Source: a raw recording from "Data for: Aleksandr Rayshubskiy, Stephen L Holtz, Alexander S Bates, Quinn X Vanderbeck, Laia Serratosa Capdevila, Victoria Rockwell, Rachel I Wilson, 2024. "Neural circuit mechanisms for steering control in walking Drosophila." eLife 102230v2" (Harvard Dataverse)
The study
The authors investigate neural circuits for steering in walking Drosophila. This part of the deposit has 177 two-photon trials of the central complex from four experimental and four control flies. Names suggest GCaMP6f in E-PG compass neurons, with pump puffs (presumably ATP) meant to activate P-EN1 neurons through the ATP-gated channel P2X2.

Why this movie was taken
It is control fly 01, trial 10, inferred to carry the P2X2 transgene without a P-EN1 driver and to be tethered on a ball. Top: green is inferred GCaMP6f, magenta the red detector (source unknown). Bottom: green dF/F of the same field, black-red-yellow-white for 0 to 1.8, relative to each pixel's 20th percentile. There are 250 frames, 0.2421 s each, covering 0 to 60.5 s. Inferred puffs: 3.4, 8.0, 16.9, 22.5, 28.9, 36.3, 44.3, 51.0, 57.2 s; substance, dose and site are unrecorded. Each frame averages 3 volumes of 16 planes (nominal 4 µm step), so depths overlap. It is smoothed, without motion correction, so brain movement can alter dF/F. Neuropil, orientation and scale are not given; walking is not shown.

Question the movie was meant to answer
Without a P-EN1 driver, does the level or position of the green signal change over the minute, and is any change related to the puff times?

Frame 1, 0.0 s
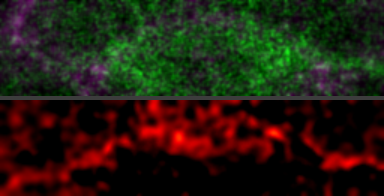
E-PG compass neurons, the inferred GCaMP6f carriers, encode the fly's heading. Each links a wedge of the ellipsoid body to a glomerulus of the protocerebral bridge and also sends an axon to the gall, so a single local "bump" of activity in the ring appears as matching peaks in the two halves of the bridge (PMC5440168). In other work, P-EN1 neurons combine E-PG input with turning signals in the bridge and project back to the ring with an offset, which pushes the bump round as the fly turns. Puffed ATP should depolarise P-EN1 cells only if they express P2X2. This fly probably lacks that driver, so the trial tests what remains: spontaneous or walking-related bump movement, leaky P2X2 expression, or mechanical effects of the puff.

Before the first inferred puff, the labelled neurites form a broad arch: two limbs around a dimmer centre, joined by tissue that is cut off at the field edge, with thinner lateral extensions. This fits an obliquely viewed ellipsoid body better than the bridge, but does not establish it. Calcium-dependent fluorescence is modestly above its low baseline in patches along the arch and its flanks, with no single dominant peak. The elevation follows one margin of the arch while the tissue beneath sits at or below baseline, and the whole brain is displaced toward that margin, so movement explains this pattern at least as well as weak activity in several places.

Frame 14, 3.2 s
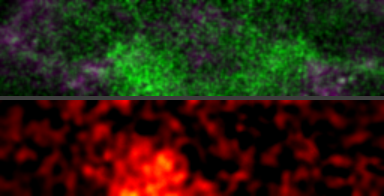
The E-PG population now concentrates its activity in one place: calcium rises across one limb of the arch, reaching a dF/F of very roughly 0.6 to 0.9, while the opposite limb stays near baseline. The rise is hinted at around 2.7 s and is strong by 3.2 s, just before the inferred puff at 3.4 s, so the puff is unlikely to be its cause. It is probably a spontaneous or walking-related bump, strengthened by recurrent excitation and sharpened by inhibition, as known from other work on the ring.

The rise fills a broad patch, and the GCaMP signal itself brightens there by about 30% with almost no red-channel change, which favours calcium over a simple sideways shift, though depth movement remains possible. By contrast, the thin elevation along the arch and flank came and went within half a second, strengthening the displacement explanation. The single peak, without a partner in the other limb, supports the ellipsoid body reading, but does not settle it.

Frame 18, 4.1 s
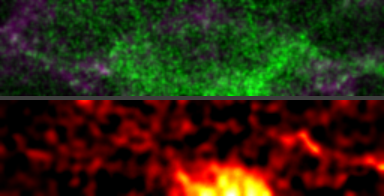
The E-PG bump leaves its limb and travels through the connecting tissue toward the opposite limb, as the compass would do if the fly's heading signal turned. At 3.4 s activity still sits where it was. By 3.6 s a second lobe appears beside it, and by 3.9 s the old site has largely faded as the peak moves on. By 4.1 s dF/F there has climbed past about 1.2, and GCaMP brightens along the same path. This handover suggests neighbouring wedges being recruited while inhibition silences those behind, and a single travelling peak strengthens the ellipsoid body reading.

The movement begins within a frame or so of the inferred puff, but one coincidence cannot separate a puff effect from a voluntary turn, a startle-evoked turn or leaky P2X2. Thin streaks also reappear along the opposite limb's outer edge and lateral extension, probably from brain displacement, which cannot easily explain the broad bump's progression.

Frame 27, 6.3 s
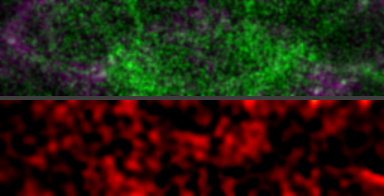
The E-PG bump stalls and then collapses, rather than completing its journey into the opposite limb. It stays strong in the connecting tissue at 4.4 s, creeps slightly further by 4.9 s as it shrinks, and is gone by 5.3 s, with GCaMP dimming at the same place. Losing it within about 0.4 s is plausible for GCaMP6f once firing stops. The input sustaining the bump may have weakened, as can happen when a fly stops walking. Alternatively, because this tissue is cut off by the field edge, the bump may have moved out of view.

No clear successor forms. Faint elevations, first around the original limb and then in the opposite limb at 6.3 s, barely exceed the flicker. Both limbs remain visibly fluorescent but near baseline, probably at resting GCaMP levels. The thin edge streak outlasts the bump, fading only by 6.3 s, which supports its separate origin in displacement. There is no sustained activation after the 3.4 s puff.

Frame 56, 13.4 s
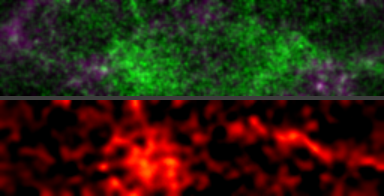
The E-PG population moves its activity from one limb to the other and back without needing a puff at each move. Calcium is weakly raised in the original limb by 7.5 s, before the inferred 8.0 s puff, and forms a clear patch there at 8.7 s. It falls to near baseline by 9.7 s, and activity appears at the opposite limb's base about 10.9 s, nearly three seconds after that puff. It is strongest there around 11.4 s and reaches up into the opposite limb by 11.7 s. It then sweeps back in steps: at the field edge at 12.1 s, in the connecting tissue by 12.6 s, and in the original limb by 13.1 to 13.4 s. No puff is listed between 8.0 and 16.9 s, so the earlier shift near 3.4 s need not have been puff-driven either.

This graded return, with neighbouring regions taking over in order, is what a rotating heading signal should look like, whereas the outward route is unseen. The inactive limb is largely at or below baseline, as ring-wide inhibition would produce. The brain shifts toward the field edge near 12.1 s, so part of the apparent drop out of the opposite limb may be displacement.

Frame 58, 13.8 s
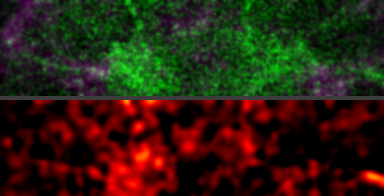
The E-PG bump holds in the original limb and begins to weaken, with no handover to the opposite limb. At 13.6 s it is still a broad patch, with a brief peak above a dF/F of about 1 where the limb meets the field edge. By 13.8 s the patch is patchier and weaker, though clearly above the opposite limb. The edge peak lasts a single frame, so it could be noise, tissue movement or activity partly outside the view, and I would not read it as a shift in heading. Recurrent excitation is probably sustaining the bump, and no puff is listed here to explain either its persistence or its weakening.

The opposite limb's thin streak disappears by 13.6 s while the bump persists, so the two can separate even though they appeared together earlier. At 13.8 s fine processes above the limbs and the far lateral extension stand out instead, consistent with small brain displacement bringing different neurites into position.

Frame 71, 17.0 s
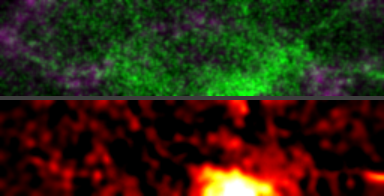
The E-PG bump fades, re-forms in the original limb, then travels through the connecting tissue toward the opposite limb, growing stronger as it goes. The old patch dissolves into flicker by 14.8 s. A weak focus appears at the limb's base at 15.6 s and broadens by 16.0 s, and by 16.5 s calcium has spread along the connecting tissue with its peak further along. At 17.0 s the peak lies near the opposite limb's base, saturating the 1.8 dF/F scale, and the original limb is near baseline. This is probably sequential recruitment of neighbouring wedges with inhibition behind, as expected when heading rotates.

The migration was under way before the 16.9 s puff, so that puff did not start it. Its final surge could be puff-related, but faster turning or walking can also strengthen the bump, as known from other work. GCaMP brightens without matching red signal, favouring calcium over displacement, although depth movement remains possible.

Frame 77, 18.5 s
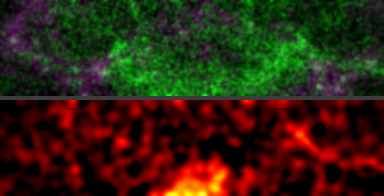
The E-PG bump reaches its maximum near the opposite limb's base, then weakens and shifts back toward the original limb, so the heading signal probably reverses instead of completing its journey. Calcium stays off the top of the scale at 17.3 s, creeps slightly further into the opposite limb by 17.7 s as it declines, and is only a weak, spread-out elevation by 18.2 s. At 18.5 s a compact peak above a dF/F of about 1 re-forms in the connecting tissue, closer to the original limb, and GCaMP dims at the old site. Drive may have dropped and then returned with an opposite turn, although the field edge could hide part of the route.

The surge after the 16.9 s puff fades within about a second, so it leaves no sustained activation. The opposite limb's edge streak sharpens by 17.5 s and persists as the bump fades, again suggesting displacement, perhaps from the puff or from walking.

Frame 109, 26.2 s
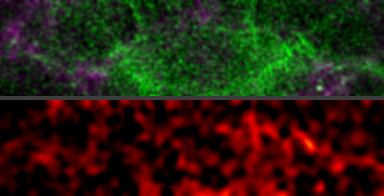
The E-PG population falls quiet, rebuilds a bump in the original limb, then moves it to the opposite limb's base, where it produces the strongest activity so far. By 19.7 s the earlier peak is gone. A faint patch occupies the original limb at 21.1 s and grows into a clear bump at 22.6 to 22.8 s, around the 22.5 s puff. By 23.3 s only a weak elevation remains in the connecting tissue. Calcium is high near the opposite limb's base by 23.6 s, saturates the dF/F scale over a broad patch from 23.8 to 24.8 s, and is declining by 25.0 s. At 25.3 to 25.5 s weak activity extends back through the connecting tissue to the original limb's base, and by 26.2 s it is flicker. The heading signal probably rotated one way, held for about a second, then turned back as drive dropped.

The relocation begins about a second after the puff, so a startle, a turn or leaky P2X2 could contribute. However, a similar shift occurred near 11 s, almost three seconds after a puff.

The opposite limb's edge streak brightens and fades with this bump, four times stronger than at similar brain displacements without one. It is therefore probably partly calcium in E-PG processes leaving the ring, perhaps axons to the gall (PMC5440168), and not displacement alone.

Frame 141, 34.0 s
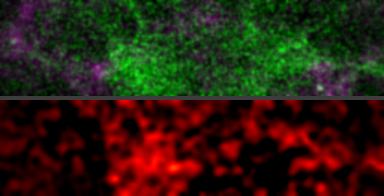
The E-PG bump re-forms weakly in the original limb, builds strongly near the opposite limb's base, then travels back and holds. Calcium is diffuse at 27.5 s, and a weak patch occupies the original limb at 28.9 s. Weak activity spreads into the connecting tissue at about 29.2 to 29.6 s, but by 30.1 s it hugs the original limb's base. Between 30.6 and 30.9 s the opposite limb's base lights up abruptly, and at 31.3 s the peak saturates the scale while the original limb is near baseline. The return is graded: at 31.8 s activity spans the connecting tissue, by 32.1 s it reaches the original limb's base, and it peaks there at 32.3 s before becoming weaker by 34.0 s. The heading signal probably swung one way and then rotated back through neighbouring wedges.

The strong peak begins nearly two seconds after the 28.9 s puff, late for direct ATP gating, and the return has no listed puff, so turning or walking is the likelier cause. Fine edge and lateral streaks sharpen at 28.9 s with no strong bump present, which suggests brain displacement there.

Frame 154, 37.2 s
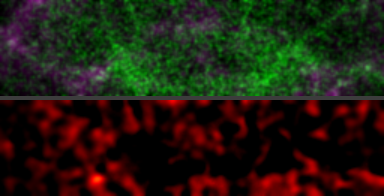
The E-PG bump surges in the original limb, then fades and gives way to weak activity nearer the opposite limb. At 34.5 s calcium shrinks to the field edge while streaks brighten beside both limbs and along the lateral extension. The whole brain shifts toward the field edge at that moment, so this dip is probably displacement, not a loss of activity. The bump is broad again by 35.0 s, and at 35.5 s it nears the top of the 1.8 dF/F scale, with GCaMP brightening in place. Stronger drive, perhaps from faster walking or turning, is a plausible cause, with no puff listed since 28.9 s. Resting GCaMP is similar here and near the opposite limb's base, so the weaker peaks usually seen in this limb are not simply a baseline effect.

The bump is already weaker at 36.2 s, so the 36.3 s puff did not start its decline. By 36.7 s weak activity spreads along the connecting tissue, and at 37.2 s it extends to the opposite limb's base, with the original limb near or below baseline. The heading signal is probably rotating, but the puff could have contributed to this later shift.

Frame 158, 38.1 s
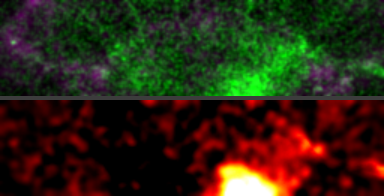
The E-PG population concentrates its activity into a strong bump near the opposite limb's base, amplifying the weak activity that had just reached it. Calcium starts to rise there by 37.4 s, approaches the top of the 1.8 dF/F scale at the field edge by 37.7 s, and forms a broad saturated patch by 38.1 s. GCaMP more than doubles there while the red signal rises by only about 10% or less, and the original limb drops below its usual resting level. Recurrent excitation is probably amplifying a newly selected heading while inhibition holds other wedges down.

A weaker rise spreads up the opposite limb, perhaps recruiting neighbouring wedges. Its sharp outer-edge spots and the lateral streak may combine calcium in E-PG processes with displacement.

The surge begins about a second after the 36.3 s puff. Strong activity here has now followed puffs at delays from under half a second to nearly three seconds, and once began before the puff. That spread argues against direct ATP gating. The surges have come every 5 to 8 s, about as often as the puffs, so repeated near-coincidences are expected even without an indirect effect such as startle, although one remains possible.

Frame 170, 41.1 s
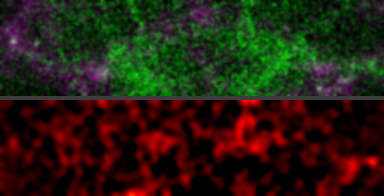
The E-PG bump leaves the opposite limb's base and climbs into the limb itself, which it had entered only weakly near 11.7 s. At 38.6 s activity at the field edge weakens as calcium rises above it. By 39.1 s the peak is in the upper limb, with a trail back to the base, and by 39.6 s it is a compact patch saturating the scale while the base is near baseline. GCaMP brightness follows the same route, so neighbouring wedges are probably recruited in sequence as heading rotates, supporting the recruitment suggested at 38.1 s.

The bump holds at 40.1 s, collapses by 40.6 s and is at flicker level by 41.1 s. This loss occurs well inside the field, so drive probably fell, though a depth shift remains possible. A thin process above the limb stays slightly raised longest, from residual calcium or displacement. No puff is listed after 36.3 s, so neither the climb nor the collapse needs one.

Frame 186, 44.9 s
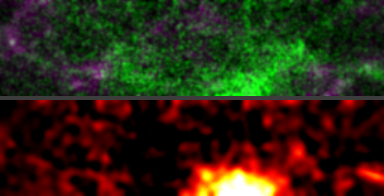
The E-PG population stays quiet for about three seconds, then abruptly forms a strong bump at the opposite limb's base. Through 44.2 s both limbs remain near baseline apart from weak flicker and a brief, faint patch low in the original limb at 43.0 s, so no heading peak is clearly held in view. Calcium starts to rise at that base at 44.5 s, and by 44.9 s it saturates the dF/F scale and spreads into the connecting tissue. GCaMP roughly doubles there with only a small red-channel rise, while it dims in the original limb, as recurrent excitation with ring-wide inhibition would produce.

This onset falls within about 0.3 s of the 44.3 s puff and starts from quiet, a suggestive coincidence. Startle, resumed walking or a turn could be the route, and leaky P2X2 remains possible. However, it also comes about seven seconds after the previous surge began, within the 5 to 8 s spacing of the earlier surges, so chance timing could explain it. The lateral streak sharpens too, hinting at brain movement, which alone poorly explains so broad a rise. Activity just beyond the field edge may also have entered view.

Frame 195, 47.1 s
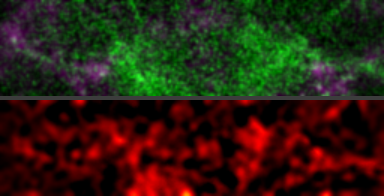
The E-PG bump holds at the opposite limb's base for about a second, then weakens and drifts back through the connecting tissue toward the original limb. Calcium still saturates the dF/F scale at 45.2 s and 45.7 s, then shrinks against the field edge by 46.2 s. At 46.4 s a weaker, wider elevation lies closer to the original limb, and by 47.1 s a faint patch sits at that limb's base. The original limb is below baseline while the bump is strong and its GCaMP recovers as the bump fades, consistent with ring-wide inhibition lifting. Drive probably fell as the heading signal turned back, though part of the route may be out of view. A second weak patch in the opposite limb at 47.1 s leaves no clear single heading.

The response near the 44.3 s puff thus lasts under about two seconds, leaving no sustained activation. The opposite limb's edge streak is brightest around 45.7 to 46.4 s, about a second after the bump's own peak. The brain is displaced then, but displacement of that size brightens the streak much less when no bump is present, so calcium in processes of nearby E-PG neurons probably adds to it.

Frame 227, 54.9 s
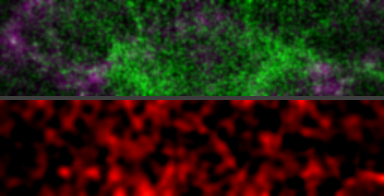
The E-PG population alternates twice between weak activity around the original limb and a bump near the opposite limb's base. A low elevation along the original limb's base at 48.4 s moves into the connecting tissue by 48.6 s and on to the opposite limb's base, where it saturates the dF/F scale at 49.3 s. By 50.1 s it is a weak band along the field edge, and by 51.0 s a weak patch is back in the original limb, fading by 52.2 s. A second, weaker bump rises from about 52.7 s, peaks near 53.2 s, then passes back through the connecting tissue at 53.9 s to the original limb at 54.4 s, and is flicker by 54.9 s. The original limb dims both times the other site is active, consistent with recurrent excitation and ring-wide inhibition as heading swings out and back through neighbouring wedges.

The first surge begins over four seconds after the 44.3 s puff and precedes the 51.0 s one. The second begins about 1.7 s after the 51.0 s puff, late for direct ATP gating. This weakens the puff-related case raised by the coincidence at 44.5 s.

The opposite limb's edge streak sharpens with both surges, so walking may drive E-PG activity and brain displacement together. Displacement may also bring active tissue past the field edge into view.

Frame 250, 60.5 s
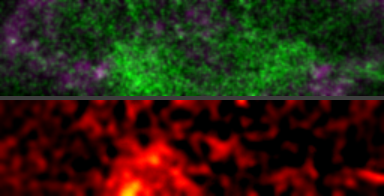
The E-PG population rises from quiet to a strong bump in the connecting tissue, which shifts toward the opposite limb's base, collapses, and is succeeded by activity in the original limb. Only a weak elevation lines the field edge at 56.9 s. By 57.1 s dF/F in the connecting tissue already exceeds 1, and it saturates the scale from 57.3 to 57.8 s as the original limb's base joins in and then drops out. At 58.6 s the peak is weaker and further along. By 59.0 s it is a faint focus, a weak patch appears in the original limb at 59.3 s, and by 60.5 s a broad patch fills that limb, with GCaMP brightening. Heading probably rotated one way, then back.

The surge was already under way by the time of the 57.2 s puff, so that puff did not start it, although it could have influenced what followed. The brain also swings away from the field edge at this moment and streaks sharpen along both lateral extensions, so displacement may have exposed active tissue and exaggerated the onset.

Over the minute, E-PG activity changes greatly in level and position. About ten surges recur 4 to 8 s apart, some beginning before a puff and others one to four seconds after, which argues against a fixed puff response. Without walking data, an intermittent influence remains possible.

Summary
E-PG neurons carry a heading estimate as a calcium bump. In other work, recurrent excitation sustains it, inhibition suppresses competing sites, and P-EN input rotates it as the fly turns (PMC5440168). Here the labelled arch starts with patchy, low activity (0 s). A bump forms in one limb by 3.2 s, travels through the connecting tissue (3.6 to 4.9 s) and collapses by 5.3 s. Activity then swings repeatedly between this limb and tissue nearer the opposite limb, with peaks there near 11.4, 17.3, 24.3, 31.3 and 38.1 s; the one at 24.3 s is the strongest of the movie. At 38.6 to 39.6 s the bump climbs into the opposite limb. It is lost by 41.1 s, and about three quiet seconds follow. Strong activity returns near 44.9, 49.3, 53.2 and 57.6 s, and the first limb is active again at 60.5 s. The inactive side often dims, consistent with inhibition. A single moving peak and limbs around a dim centre favour the ellipsoid body, but neuropil and walking remain unconfirmed, and the field edge hides part of the route.

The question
Yes, the level and position of the GCaMP signal both change, and the movie shows this clearly: compare 13.4 and 60.5 s (first limb active) with 17.0 and 38.1 s (near the opposite limb's base) and 41.1 s (quiet). Overall brain displacement does not track these surges. It answers the puff question only partly. Activity near the opposite limb's base is on average higher in the three seconds after a puff than chance timing predicts (about 2% by shifting the trace, without correction for trying several windows), and the 44.5 s onset follows a puff closely. However, the surges near 16.5 and 57.1 s began before the nearby puffs, those beginning near 10.9 and 48.6 s came about three and four seconds after one, and the surges recur every 4 to 8 s, about as often as the puffs. In another trial of this fly (trial 12) similar surges recur every 4 to 7 s and do not increase after puffs, and a second control fly shows bump movement with no puff logged. I see no fixed or sustained response. Startle, turning, leaky P2X2 or brain displacement could still contribute intermittently.

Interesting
1. The bump mostly swings out and back and is not seen to circle the ring. It returns through the connecting tissue to the first limb at 12.1 to 13.4, 18.2 to 18.5, 31.8 to 32.3 and 53.9 to 54.4 s, whereas at 38.6 to 39.6 s it continues into the opposite limb. This could reflect alternating left and right turns. Confidence is high for the returns and low for the cause. Ball tracking with the whole ring in view would test it.

2. Localised activity disappears for about three seconds (41.1 to 44.2 s), after a collapse well inside the field. The network may lose drive when the fly stops, or the bump may be out of view. The quiet is fairly certain, its cause is not. Walking records and a full-ring view would separate these.

3. Strong peaks recur near the opposite limb's base, whereas the first limb is weaker, even in its surge at 35.5 s. Resting GCaMP is similar at the two sites, so a raised baseline does not explain it. Stronger drive during some turns, preferred headings, or a better-sampled part of the ring could. Confidence is moderate for the difference and low for its cause. Signal per wedge across trials, with heading recorded, would test it.

